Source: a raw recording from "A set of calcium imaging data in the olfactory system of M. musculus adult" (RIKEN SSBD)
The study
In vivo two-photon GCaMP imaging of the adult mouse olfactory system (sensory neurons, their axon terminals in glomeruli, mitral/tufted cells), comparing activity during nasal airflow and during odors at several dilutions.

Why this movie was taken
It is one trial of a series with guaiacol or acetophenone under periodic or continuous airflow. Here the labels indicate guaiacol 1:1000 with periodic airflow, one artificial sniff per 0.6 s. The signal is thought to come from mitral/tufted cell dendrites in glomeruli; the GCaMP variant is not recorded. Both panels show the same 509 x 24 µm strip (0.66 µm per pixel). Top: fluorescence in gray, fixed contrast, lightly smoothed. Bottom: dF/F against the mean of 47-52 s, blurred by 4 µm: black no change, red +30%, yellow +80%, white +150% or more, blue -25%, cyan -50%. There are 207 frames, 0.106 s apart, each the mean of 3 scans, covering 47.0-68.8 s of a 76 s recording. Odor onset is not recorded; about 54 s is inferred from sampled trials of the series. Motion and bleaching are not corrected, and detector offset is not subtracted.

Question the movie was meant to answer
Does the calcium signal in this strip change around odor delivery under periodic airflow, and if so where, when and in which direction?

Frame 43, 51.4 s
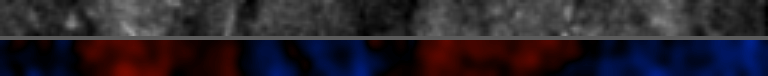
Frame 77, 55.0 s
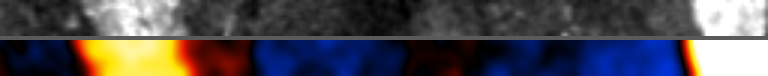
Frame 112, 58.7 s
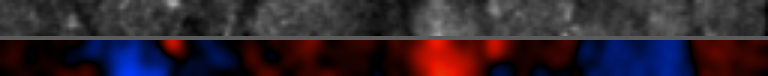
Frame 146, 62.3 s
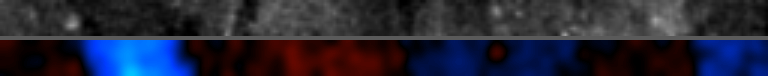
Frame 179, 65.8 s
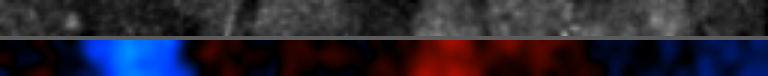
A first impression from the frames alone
The undershoot builds up during the odor, between sniffs, and odor removal only unmasks it. The kymograph shows this glomerulus's troughs sinking from about baseline near 57.5 s to roughly 25% below its mean by 59.4-60.0 s. Brief calcium pulses still ride on top with each sniff until about 60.3 s. Most of the depth of the later undershoot is therefore already present before the presumed odor offset; what ends at 60.4 s is the pulse. The earlier notes treat the undershoot mainly as an after-effect of offset. A hidden loss of tonic drive that grows while odor still evokes pulses fits progressive sensory desensitisation, or slow inhibition recruited during the odor. It fits a rebound triggered by offset less well. The mechanism is inference.

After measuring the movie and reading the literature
Quiet between sniffs begins before odor ends
In one small region of a mouse's olfactory bulb, the calcium level between sniffs sinks below its earlier low point while guaiacol still evokes a pulse with every sniff, so part of the long dim period after the odor has already begun during it; whether that is lost background activity or briefer pulses is not settled.

Guaiacol drives this glomerulus's mitral/tufted tuft to pulse with each artificial sniff; the pulses shrink over about ten sniffs, and the tuft then stays deeply dim for about five seconds before recovering in part. The first reader proposed that the dimming builds during the odor and is only unmasked when pulses stop.

One part fails as worded. From the pre-odor trough, only 1 of 4 guaiacol trials covers more than half the depth before the last pulse (58, 50, 28 and 26%). The underlying pattern holds: troughs sink under persisting pulses in 4 of 4 trials, in the main one from -0.08 at 57.0 s to -0.24 at 60.1 s, against pre-odor -0.12 and a plateau of -0.33.

Smaller pulses alone would lower troughs, because the indicator decays slowly. At near-matched peak height, 3 of 3 late sniffs in the two periodic trials dip below every pre-odor trough, in the gray panel's core as well. In the last odor sniffs, 11 of 11 testable decay steps follow the post-odor path to the floor, while pre-odor steps lie above it in the three trials where this can be tested. So little activity remains between late odor sniffs. That this is lost tonic drive rather than briefer pulses is likely but open: simulation shows pulse width matters, and odor sniffs 2-4 decay much like pre-odor ones. Gradual growth is not shown.

Glomerulus-wide uniformity is not shown either; the right edge keeps its pulses and shows only a weak effect. Averaging, blur, drift and clipping do not account for it.

In 6 of 6 trials with two odors the plateau sits at nearly one gray level despite baselines differing 1.7-fold. I infer near-silence, in line with basal activity that TTX lowers to a uniform low. In 2 of 2 acetophenone trials the glomerulus sinks below baseline before the presumed offset, with no extra drop there, which argues against an offset-triggered rebound.

Cause is untested. Sensory adaptation fits peripheral habituation and suppression with reduced glutamate. Inhibition is a serious alternative: neighboring tissue is depressed during the odor.

The record has no paper text, and the probable source could not be read. Adaptation and suppression are known; the passages I read do not describe late pulses falling to the post-odor floor. With one glomerulus, apparently in one animal, this is a modest new case of a known kind.

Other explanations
1. Smaller and briefer pulses plus indicator decay, no lost tonic drive. For: lag-3 fractions above; simulation shows pulse width alone shifts troughs. Against: in continuous flow a pre-odor drive of about +0.09 per step is absent in late odor gaps, though flow itself may be pulsed during the odor there. None of three simulated settings gave the observed combination (pre peak 0.11 and trough -0.12; late peak 0.09-0.14 and trough -0.24), but they were not fitted. 0.3 as the whole story.
2. Slow inhibition or afterhyperpolarization recruited during the odor. For: a neighboring domain (600-680 px) and G1's flank (190-240 px) are depressed during guaiacol, so suppression is present in the strip. Against: no direct evidence; not excluded. 0.35 as main cause.
3. Rebound triggered by offset. Against: late decays already head to the floor; with acetophenone no added drop at presumed offset. For: the remaining 42-74% of the descent from the pre-odor trough appears after the last pulse, though decay explains that. 0.05 as sole cause.
4. Motion, bleaching, clipping. Against; signal partly recovers from about 65-66 s. 0.02.
5. Mixed dendrites: some silenced, others pulsing. For: edge keeps its pulses and shows only a weak deeper trough; core is darkest. Core also pulses. 0.3 as a contributor.
6. Averaging or sampling: 5.7 frames per sniff jitters peaks and troughs, but the simulated trough spread with 3-scan averaging is 0.011-0.019, against a shift of about 0.11. 0.03.

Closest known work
Nearest: PMC8059884 (opened): glutamate and calcium on mitral/tufted dendrites. Same: responses adapt over successive inhalations; suppression below baseline often comes with reduced glutamate; adaptation of sensory input offered as one cause. What is left as new: the sinking between-sniff level under persisting odor pulses, and late pulses decaying to the same floor that follows the odor; the passages read do not describe either.
- PMC4585128 (opened): glomerular habituation after 30 s odor, attributed to reduced peripheral input; nerve stimulation still works. Tests later responses, not the between-sniff level.
- PMC8474650 (opened): output adapts more than input; rare off-responses, some followed by suppression. No hit for undershoot.
- PMC6597857 (opened): inhalation-locked suppression at 0.25 Hz, dependent on baseline activity.
- PMC13116878 (opened): basal glomerular activity partly driven by airflow and sensory firing; TTX lowers it to a uniform low.
- PMC4672005 (opened): adaptation over sniffs resembles a lower concentration.
- PMC8127944 (opened): onset and offset dynamics left out of its analysis.
- Not opened, abstract only: PMC7335155, PMC4463813.

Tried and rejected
- Raw trough fraction as sole test: rejected; residual calcium differs with pulse size.
- Single-exponential deconvolution: at decay time 0.30 s it goes below the floor, at 0.15 s it stays above until the last sniff; G3 shifts with decay time too. Support only.
- Trough/peak ratio using the deepest point: depends on how long each trough lasts (last sniff 0.10-0.17). Replaced by equal-lag fraction: last sniff vs the one before 0.27/0.28 (32), 0.22/0.28 (31), 0.31/0.34 (30), but 0.42/0.30 in 29, where the sampled peak is flat.
- 'Small step at acetophenone offset' (0.025-0.03 from window means): withdrawn; extrapolated slope explains it. The slope does flatten near the presumed offset, which could be a floor or offset timing.
- Gray panel as absolute F: contrast zero unknown (colour dF/F is about 0.38-0.47 of gray dF/F); used for plateau comparison and for repeating the matched-peak test.
- Simulated nulls: three settings, not fitted, cannot rule out narrower pulses.
- Motion, clipping, bleaching: tested, rejected.
- Projection, blur, excerpt: the 4 µm blur mixes space, not time, and the lightly smoothed gray panel agrees; 3-scan averaging is too small; the 47-52 s reference rescales but cannot make troughs sink. The excerpt ends at 68.8 s, before full recovery, in all but movie 29.

